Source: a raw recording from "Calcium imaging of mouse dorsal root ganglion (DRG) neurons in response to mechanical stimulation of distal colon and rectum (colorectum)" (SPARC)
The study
The authors image whole dorsal root ganglia (DRGs, T12 to S1) ex vivo, still connected to the colorectum, to characterize the chemosensitivity of colorectal afferents and locate them. Mechanical stimuli (distension, mucosal shear) come before chemical ones.

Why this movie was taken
It is one of many recordings of mechanically evoked activity, not chosen for what it shows. L2 DRG, female, 19.5 weeks, zymosan group (treatment not explained). VGLUT2 sensory neurons express GCaMP6f, brighter when calcium rises; few of a ganglion's neurons serve the colon. The stimulus, inferred from the file name, is probably graded distension (15 to 60 mmHg); onset times are not recorded. Top: widefield fluorescence, reduced in size. Bottom: the same field, aligned, showing each spot's rise over baseline relative to its surroundings (black none, white 4%), lightly smoothed. It hides field-wide changes; focus shifts, movement or debris can light it up, and rings or crescents during shifts are probably dust. 175 frames, 0 to about 35 s (timed from the mouse's other recordings), one kept in 12, so brief events can be missed. Scale unknown.

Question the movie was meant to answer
Do any neurons in this ganglion change calcium during the recording, and if so, where and when?

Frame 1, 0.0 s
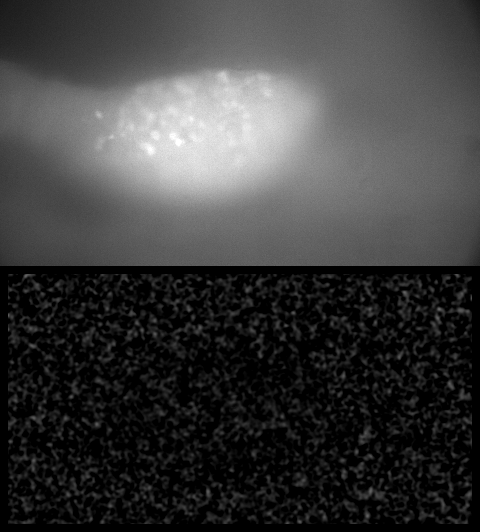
The L2 ganglion houses the cell bodies of sensory neurons, each sending one axon branch to the periphery and another to the spinal cord. Here the ganglion is the bright oval, narrowing on one side into a nerve or root; the frame does not show which. Only a small minority of its neurons probably serve the colorectum. When the gut wall is stretched, mechanically gated channels in their endings depolarize them, and spikes travel along the axon. Spikes that invade the soma open voltage-gated calcium channels, and GCaMP6f brightens; in other preparations it rises within a fraction of a second and fades over about a second or more once firing stops. Distension, if that is the stimulus, therefore asks which somata receive gut input. Zymosan in the mouse colon is used as a largely non-inflammatory model of colorectal hypersensitivity (PMC3477568) and lowers the share of mechanically silent colorectal afferents (PMC6288476), so it may have altered their thresholds.

The ganglion now appears quiet. Several dozen VGLUT2 somata stand out near the upper edge and toward the tapering end, but their brightness alone could reflect reporter level, resting calcium or focus, not firing. The rise-over-baseline map shows only faint grain, inside and outside the ganglion alike, with no soma-sized rise. Deeper neurons blur into haze, so weak activity there could go unseen.

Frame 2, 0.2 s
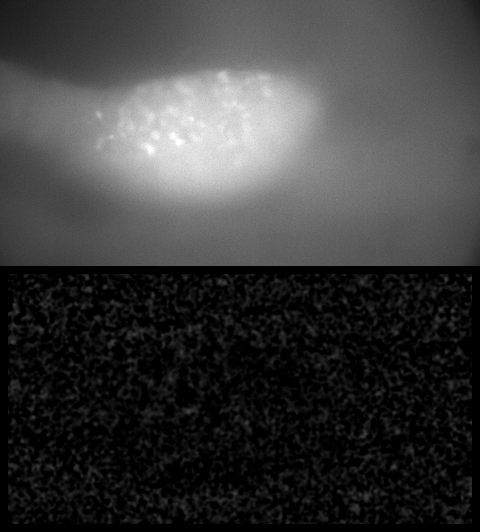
The ganglion stays quiet over these 0.2 s: no soma shows a calcium rise that stands out from noise. The same VGLUT2 somata remain distinct near the upper edge and toward the tapering end, and the rise-over-baseline map holds only fine grain whose pattern reshuffles between frames and extends well beyond the ganglion, where there are no sensory cell bodies. A firing neuron should instead give a compact, soma-sized patch on one of these cells, and GCaMP6f's slow decay should carry it through more than one frame.

So no visible neuron appears to be firing strongly enough to load its soma with calcium. Probably the gut has not yet been stretched, or none of the cells in focus supplies it; without an onset time these cannot be separated. A lone spike, or activity in the blurred deeper cells, could fall below the grain.

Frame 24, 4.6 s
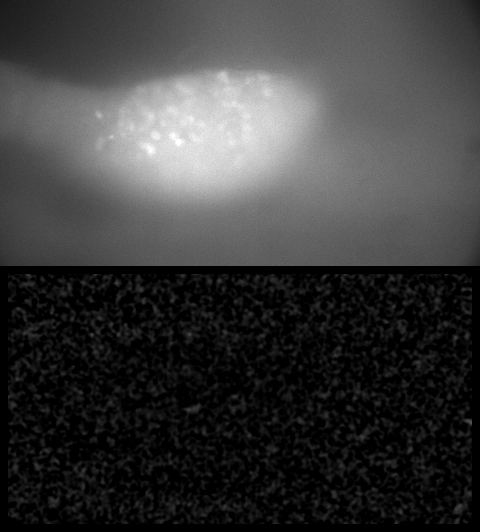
The ganglion's visible neurons still show no convincing calcium response after more than four seconds. The somata near the upper edge and toward the tapering end keep much the same relative brightness, the tissue has not moved measurably, and none develops a compact rise that builds and then decays as sustained firing should produce.

The nearest candidate is a faint, small patch beside the brightest pair of somata. It barely clears the grain, was already hinted at by 0.2 s and holds an almost constant level from about 2 s, so it does not look like a fresh response. A similarly faint patch outside the ganglion, where no soma is visible, peaks around 3.8 s and is weaker by 4.6 s. The other distension recording of this ganglion has faint patches in the same two places, so both are probably dust fixed in the optics, and signals this small need not be neuronal.

If distension has begun, it has not yet strongly recruited any neuron in focus.

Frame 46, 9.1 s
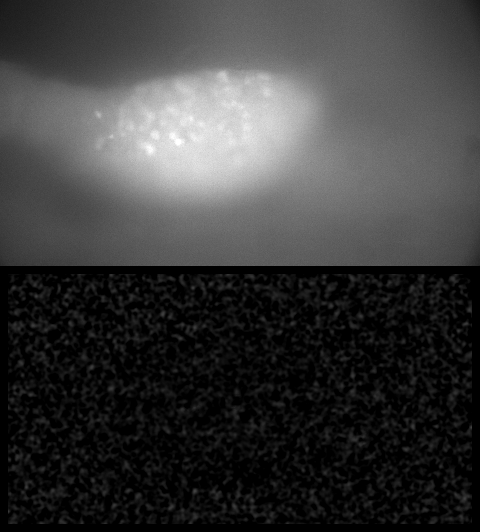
The ganglion begins to be tugged very slightly, while its visible neurons stay quiet: no soma develops a calcium rise that builds and outlasts the noise. From about 6.2 s the somata shift together, reaching roughly 4% of a soma width by 9.1 s. The other distension recording of this same ganglion makes the same small shift at the same time, whereas the flow recording with the same layer label does not. The shift is therefore probably the colorectum, filling at the first pressure step, pulling on the ganglion through its nerve. In this group's published protocol the steps are 15, 30, 45 and 60 mmHg, each 5 s long (PMC6513768).

The faint patch beside the brightest pair weakens from about 7 s and is lost in the grain by 9.1 s; the patch just outside the ganglion persists and flickers. Both are probably fixed dust rather than firing.

If this is a low distension step, no afferent in focus responds strongly enough to load its soma with calcium. Nor is any neuron that zymosan may have sensitized discharging detectably here.

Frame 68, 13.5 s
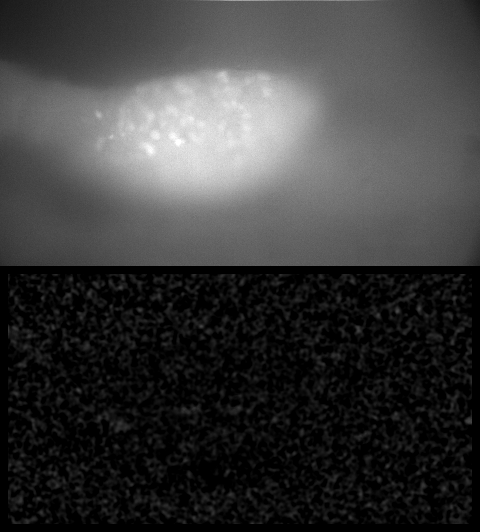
The ganglion relaxes from its first small tug and is then pulled again, and a deep neuron near the tapering end probably starts to fire with the second pull. The tissue is back at its starting position by about 11.5 s and starts to shift once more near 13.1 s, a spacing that suits repeated distension steps. The other distension recording of this ganglion repeats both shifts at nearly the same times.

Within about 0.3 s of the second onset, a diffuse patch rises near the tapering end, where no distinct soma is visible, and it is clear by 13.5 s. The displacement is still under 2% of a soma width, and a comparable tug at 6 to 11 s lit nothing there, so movement is a poor explanation. A soma blurred by overlying tissue suits the soft outline. The same place also lights up for several seconds in a flow recording from this ganglion, which supports a real cell.

A weak, elongated rise beside the brightest pair of somata comes and goes between about 10 and 13.5 s. It is probably the edge of fixed dust. No neuron in sharp focus responds.

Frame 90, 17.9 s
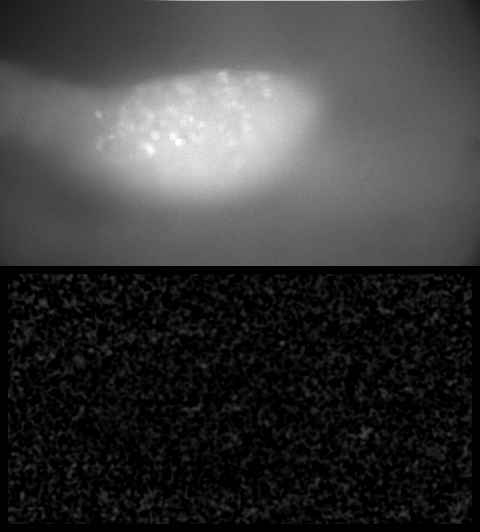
One neuron in the soma-rich upper part of the ganglion fires a short burst while the ganglion is being tugged a second time. A compact rise about one soma across emerges by 14.7 s, is clear at 15.1 s, peaks near 15.5 s, dips, and peaks again near 16.7 s at about 2% over baseline. It is weaker at 17.1 s and nearly lost in the grain by 18 s. It stays in one place between brighter somata, so the source is probably a dim or slightly deeper cell. The two peaks suit two runs of spikes opening voltage-gated calcium channels, followed by clearance. Dust is unlikely: the first tug lit nothing there, and the same spot shows a similar transient in the other distension recording of this ganglion.

The diffuse patch near the tapering end holds until about 15.5 s and sinks from about 16.5 s, as a deep neuron adapting to maintained stretch might.

The somata shift together by up to about 8% of a soma width and spring back near 17.5 s. If this is the second distension step, both cells were active during it. The burst begins nearly 2 s after the tug and starts to fade before the release, so its link to pressure is plausible but not shown.

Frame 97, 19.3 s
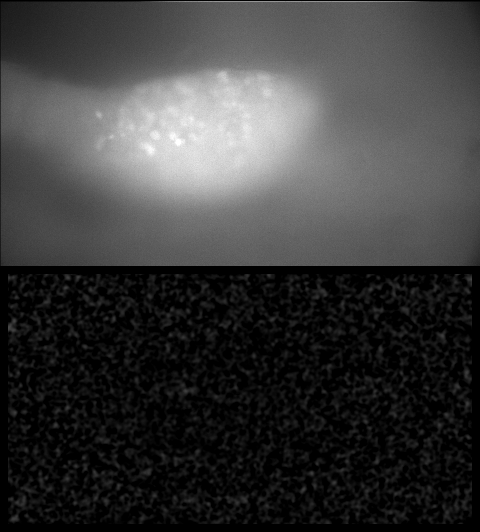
The ganglion rests near its starting position after the burst, and another neuron, just above the brightest pair of somata, begins to brighten faintly. The burst cell does not clearly fire again. Its single episode, confined to one tug, could be a rapidly adapting or variable stretch response or spontaneous firing; one event cannot decide.

The new rise climbs gradually from about 18 s and exceeds the grain by 18.5 to 19 s, while the tissue is within about 1% of a soma width of its starting position. A build-up over a second with the tissue at rest suits slow calcium loading by weak firing better than movement, though it is still faint. At 19.3 s the ganglion is pulled away again, by about a tenth of a soma width.

An elongated rise beside the brightest pair, much like the one near 13 s, lingers from 17.9 to 18.5 s and is lost by 18.9 s; it is probably the edge of fixed dust. An equally faint patch outside the ganglion also fades, so signals this small should not be counted alone.

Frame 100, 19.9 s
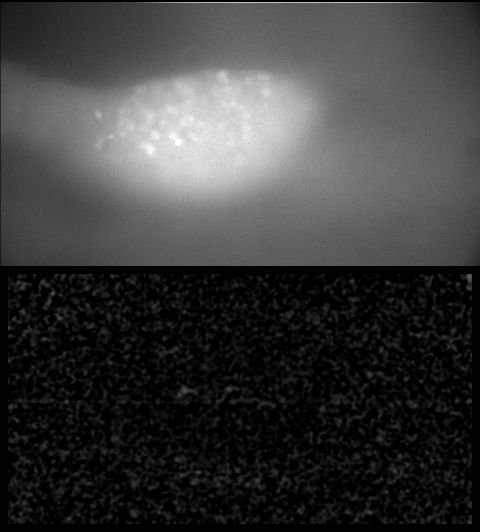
The ganglion is tugged for a third time, more strongly, while the neuron just above the brightest pair of somata keeps its raised signal. The shift grows from about a tenth to a fifth of a soma width by 19.9 s. It begins about 6 s after the second tug did, and the other distension recording shifts at nearly the same time, so it probably marks the next pressure step.

The patch above the pair strengthens slightly and gains a sideways branch as the tissue moves. The branch and a fainter, elongated rise among the neighbouring somata also appear in the other distension recording when the ganglion shifts, so they are probably dust. The compact part on its tapering-end side does not appear there and was already rising before the tug, so it probably belongs to a cell.

A thin straight line that continues outside the ganglion is probably a fixed camera pattern exposed as the alignment corrects for movement. No neuron starts a new, abrupt response with the tug.

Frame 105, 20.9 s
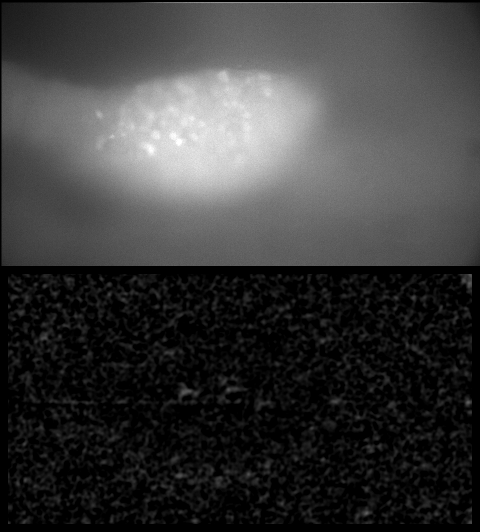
The ganglion stays tugged and creeps further, and no neuron adds a new calcium response. By 20.9 s the somata have moved together by about a quarter of a soma width, keeping their relative brightness, so this is displacement of the tissue rather than calcium entering many cells.

The signal just above the brightest pair now has two parts. A branched, arc-like part with a dark region beneath grows with the displacement, in parallel with paired arcs among the neighbouring somata and with the straight line crossing tissue and background. In the other distension recording of this ganglion the same arcs appear at the same stage, so they are probably fixed dust. The compact part on the tapering-end side is missing there, holds its brightness here and preceded the tug. It is therefore better explained by a weakly active soma, although overlap with the arc makes its level hard to judge.

Gut distension probably pulls on the attached ganglion, since the other distension recording moves in the same way at nearly the same time. If so, this step recruits no strong responder in focus.

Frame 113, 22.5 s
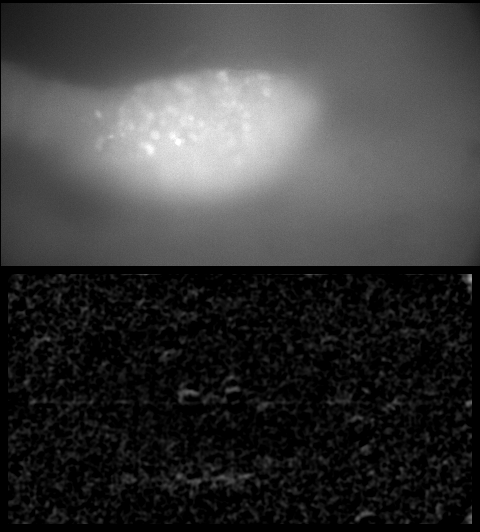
The ganglion is pulled a little further and then held, and a deep neuron below the brightest pair may be starting to load calcium. By 22.5 s the tissue has moved about a third of a soma width, mainly toward its upper edge and slightly toward the tapering end, while the somata keep their relative brightness.

The arcs among the somata keep dark undersides, and a similar arc sharpens well outside the ganglion, where no sensory cell bodies are visible, so fixed dust exposed by the shift explains these. The compact patch just above the brightest pair persists beside one arc and probably has a separate, cellular source. A diffuse band builds along the ganglion's lower border, where no somata are resolved. The same band forms in the other distension recording, so a moving or tilting tissue edge explains it better than many deep neurons firing together.

Below the brightest pair, clear of that band, a broad faint patch begins to rise at about 22.1 to 22.5 s. It is still little above the surrounding mottling, so it is only a candidate. A faint patch near the upper somata is too weak to call firing.

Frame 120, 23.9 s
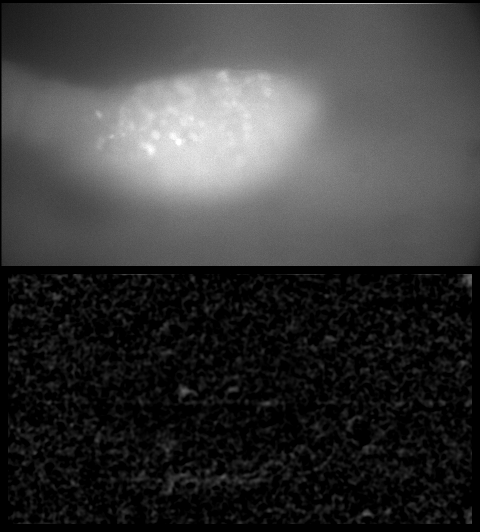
The ganglion is still held away from its resting position through 23.9 s, by about a third of a soma width, and two neurons may be active under the movement signs. A steady offset lasting several seconds suits maintained gut tension better than aimless drift.

The patch just above the brightest pair fills in to a more compact form between 22.9 and 23.7 s and keeps its brightness while the arc beside it weakens. It is therefore parting from the dust that overlaps it, as a soma with raised calcium would.

The broad patch below the brightest pair strengthens over the same period to about twice its level at 22.1 s. No soma is resolved there, so a deep neuron blurred by overlying tissue could produce it. It sits clear of the lower-border band, which loosens and fades.

The second arc, the straight line and the arc outside the ganglion all weaken by 23.9 s, in tissue and background alike, which supports fixed dust and camera pattern. The faint upper patch turns arc-like and is lost by 23.9 s, so it was probably movement too.

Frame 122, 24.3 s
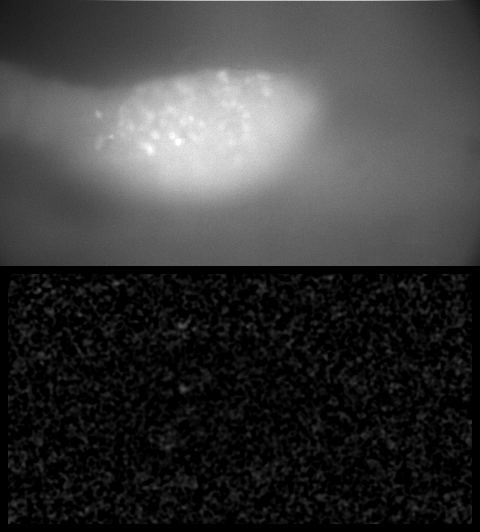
The ganglion springs back almost to its starting position by 24.1 s, and two local signals outlast the movement. The third displacement thus lasted about 4.8 s, close to the 5 s distension steps of this group's published protocol (PMC6513768).

The second arc among the somata, the straight line and the arc outside the ganglion are lost by 24.1 to 24.3 s, and the lower-border band has nearly gone. Vanishing so quickly, in tissue and background alike, fits movement rather than calcium clearance in many neurons.

The patch just above the brightest pair loses only its arc-shaped margin and stays compact and soma-sized. The other distension recording goes through the same release and leaves nothing there, so a leftover position error is a poor explanation and raised calcium in one soma is more likely. The diffuse patch below the brightest pair also persists through 24.3 s. A deep neuron still clearing calcium would do this, whereas a shifting edge should have gone with the rest.

A small curved patch at 24.1 to 24.3 s lies just outside the upper edge, so it is probably not neuronal.

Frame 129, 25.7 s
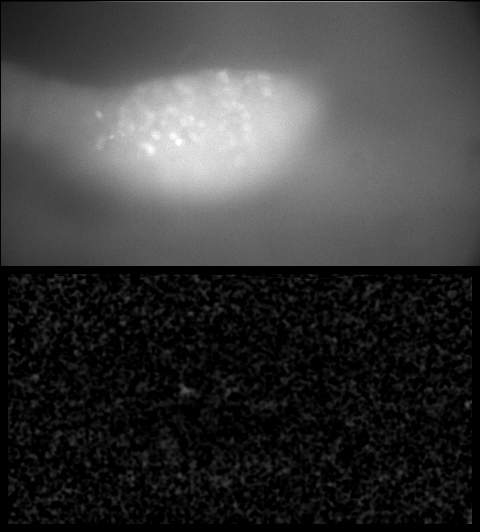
One neuron just above the brightest pair keeps a steady raised calcium signal while the ganglion rests, and a deep one below the pair seems to clear its calcium. From 24.3 to 25.5 s the patch above the pair varies no more than the noise, at about 1.5% over baseline, whereas the other visible somata change by only a few tenths of a percent. A single burst should have been fading. Low-rate firing, continuing without the tug, fits better than either a decaying transient or a response that needs maintained stretch.

The diffuse patch below the pair fades by about 25.3 s, roughly a second after the release. That is a plausible clearance time for a neuron that fired during the third tug, though its blur leaves this uncertain.

By 25.7 s the tissue starts to shift again. The upper patch broadens sideways, a faint companion appears where the second arc had been, and the lower patch hints at a return. The curved patch outside the upper edge is lost by 24.9 s.

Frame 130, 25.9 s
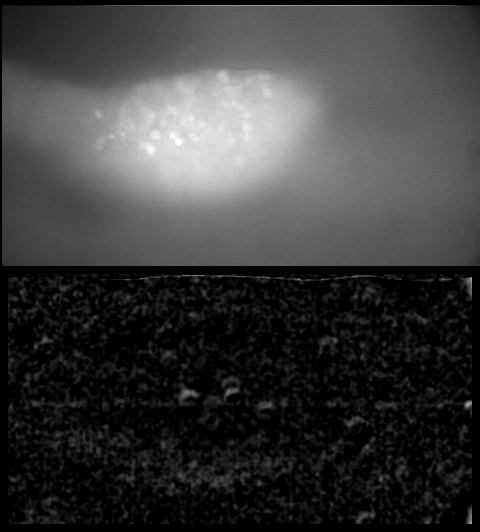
The ganglion is jerked away a fourth time, faster and further than before, and no neuron shows an abrupt response that can be separated from this movement. Within 0.2 s the tissue moves by roughly half a soma width, while the somata keep their arrangement and relative brightness. The jerk begins about 6.5 s after the third displacement did, and the other distension recording makes the same jerk about half a second earlier. Four displacements of growing size fit four rising distension steps pulling on the attached nerve much better than handling or fluid flow.

The patch just above the brightest pair again merges with a curved arc over a dark underside. The second arc returns with a ring stacked above it, and the straight line and lower-border band also come back. Similar arcs appear outside the ganglion, where no sensory somata are visible, so these are fixed dust and camera pattern. They do not explain the compact patch, which was present before the jerk.

The diffuse patch below the pair brightens again at the same time, but the surrounding tissue mottles too. Weak firing could be masked now.

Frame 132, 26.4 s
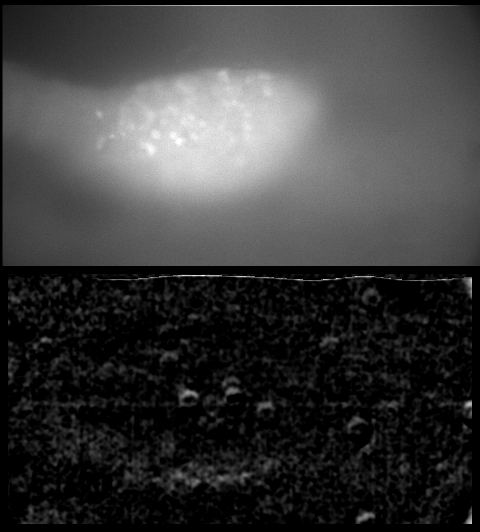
The ganglion is held displaced by about 60% of a soma width after the fourth jerk, and no neuron gives a clear new response. The somata keep their arrangement and relative brightness through 26.4 s, so the tissue is under a sustained pull, probably from the distended gut.

The arc just above the brightest pair closes toward a ring around a dark centre. GCaMP6f is largely excluded from the nucleus, so an active soma can look ring-shaped. However, a ring of similar size sharpens outside the ganglion, and the other distension recording has an arc in the same place during its matching jerk. Fixed dust is the better reading of the ring. The compact patch that preceded it survives as a spur on its tapering-end side, where the other recording has none.

The diffuse patch below the pair is at its strongest, up from its low point near 25.4 s. A deep neuron firing again with the larger step could do this, but the tissue around it mottles as well. The band along the lower border strengthens steadily yet resolves into no cells, which suits a shifting or tilting tissue edge.

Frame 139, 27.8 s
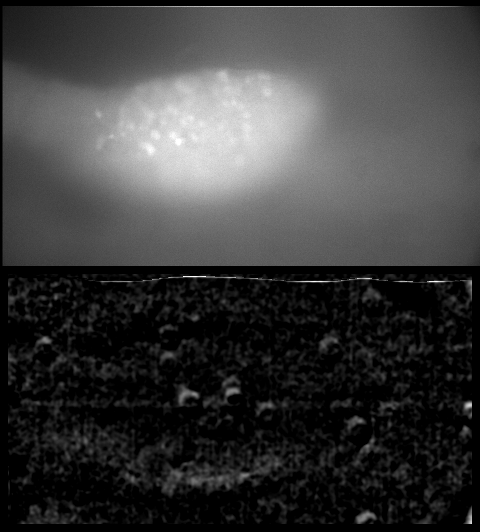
The ganglion stays displaced and creeps to about 70% of a soma width, and still no neuron shows an abrupt calcium response separable from this movement. The arc just above the brightest pair opens from a ring back into a lopsided shape, and its stacked neighbour holds. The ring outside the ganglion breaks up by 27.0 s, while other arcs there sharpen over dark centres by 27.4 to 27.8 s. Such changes in shape, in tissue and background alike, fit fixed dust as the ganglion moves. The spur on the first arc, where the compact patch lay before the jerk, remains.

The diffuse patch below the pair eases slightly, though its surroundings stay mottled. A deep neuron adapting during maintained stretch would fade like this, but movement blurs the evidence.

The ganglion may also be tilting or changing depth: fine contrast across the somata falls by a few percent, and some somata toward the blunt end look softer by 27.8 s. The persistent lower-border band fits this better than deep neurons firing together. Holding the offset for two seconds probably reflects maintained gut tension, and weak responders could be masked.

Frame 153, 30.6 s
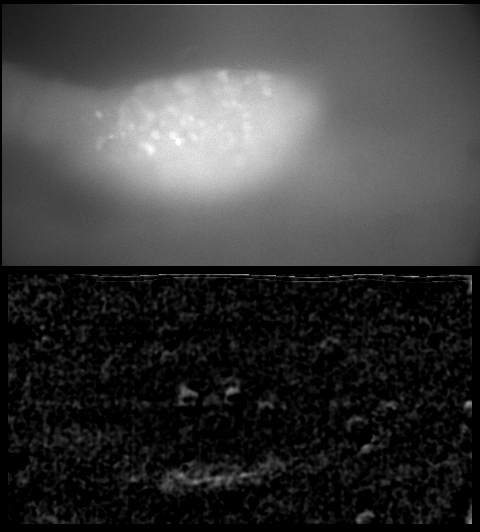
The ganglion stays displaced until about 30.4 s, then begins to spring back by 30.6 s, and still no neuron shows an abrupt calcium response separable from this movement. The arcs among the somata, the straight line and the arcs outside the ganglion dim together around the release. Such shared fading, in tissue and background alike, fits reduced displacement rather than several neurons clearing calcium at once. The compact spur just above the brightest pair is a partial exception: it grows clearer near 29 to 30 s and does not dim as much.

A faint soma-sized ring between the two main arcs is clearest near 29.2 to 29.6 s and weakens by 30.6 s. Weak firing that fills the cytoplasm but spares the nucleus could produce it, but it is more probably a cell edge or dust.

The diffuse patch below the pair sinks into the mottling by about 30 s, before the release. A deep neuron adapting to held stretch could do this, as could slow movement. The lower-border band outlasts the arcs and resolves into no cells, so the tilt may not have fully reversed. The fourth displacement lasted nearly 5 s, so relaxing gut tension at the end of a pressure step is the likely release.

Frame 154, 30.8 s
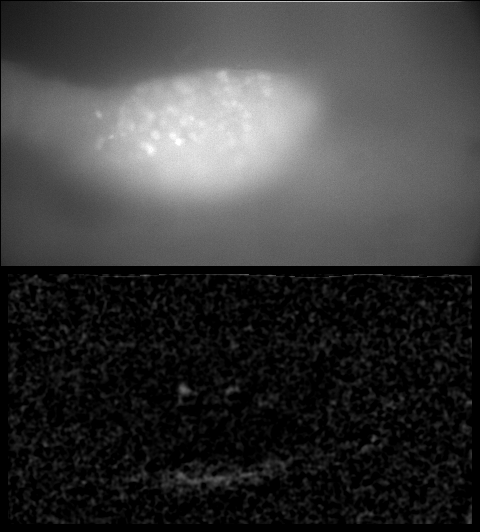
The ganglion springs most of the way back within 0.2 s, leaving one soma-sized signal just above the brightest pair. The somata keep their arrangement and relative brightness, while the straight line and the arcs outside the ganglion sink almost entirely into the grain. GCaMP6f in several firing neurons would be unlikely to clear so quickly and in step with structures in the background, so those were fixed dust and camera pattern.

The signal above the pair sheds its arc and stands out as a compact patch, as it did after the return at about 24.1 s, and it is now brighter than it was then. The second arc persists only faintly, as expected from the small remaining offset, so dust alone would predict a fading signal here, not a strong one. A soma whose calcium has risen further is the better reading. The faint ring between the arcs is gone.

The lower-border band weakens yet lingers, so the tissue's depth or tilt probably has not fully recovered. The quick return probably marks release of gut tension, since the other distension recording springs back at nearly the same time.

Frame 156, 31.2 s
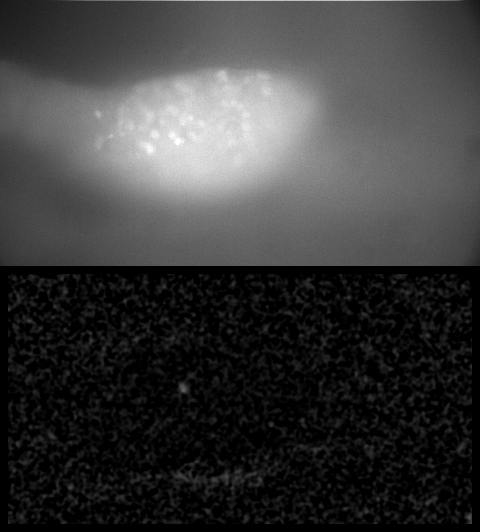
The ganglion settles toward its starting position, and one neuron just above the brightest pair of somata probably holds raised calcium. The second arc is gone by 31.0 s, and no straight line or background arc stands out, yet the compact patch hardly changes in brightness and is about as wide as a soma.

Outlasting the movement signs, as it did after the return at 24.1 s, favours calcium over displaced dust. In the other distension recording the tissue makes nearly the same excursion and return, and no patch remains at this place. Because the signal survives the release almost unchanged, it is probably not firing that tracks gut tension from moment to moment. Low-rate ongoing discharge, perhaps favoured by sensitization, would fit. A speck settling on the tissue, or a cell moving into focus, is not excluded.

The lower-border band fades further without resolving into cells, consistent with a tissue edge recovering its depth or tilt. The burst cell higher up stays silent, and no other soma clearly responds.

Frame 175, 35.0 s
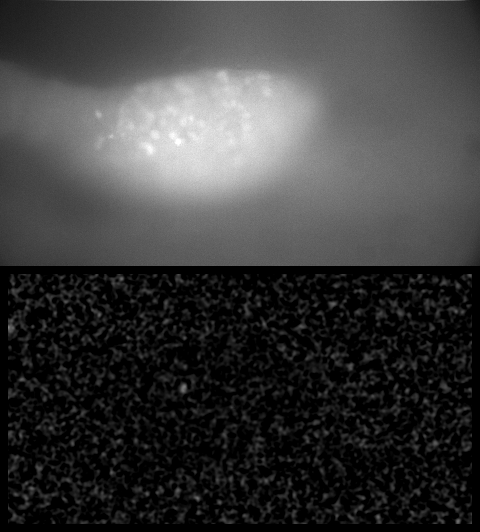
One neuron just above the brightest pair of somata probably holds raised calcium to the end, while the ganglion is nearly still and otherwise quiet. Its compact patch stays in one place from 31.2 to 35.0 s at a little over 2% above baseline, drifting slightly upward rather than decaying. It was about 1.5% between the third and fourth displacements. Other visible somata changed by only a few tenths of a percent, so neither bleaching nor a focus shift common to all cells explains it.

A single burst should have largely cleared by now. Steady low-rate firing could hold such a plateau, but the signal built slowly and did not fall when either large tug was released, so it does not behave like a response locked to distension. Spontaneous discharge, perhaps favoured by zymosan, or a slow rise in resting calcium would suit it better. The ganglion ends a few percent of a soma width from where it began. The other distension recording ends with nearly the same offset and no patch here, which argues against fixed dust. A speck on the tissue or a shift of this one cell into focus remains possible.

The lower-border band fades away by about 33.8 s without resolving into cells, consistent with the tissue recovering its depth or tilt. No other soma responds, though stronger grain at 35.0 s could hide weak signals.

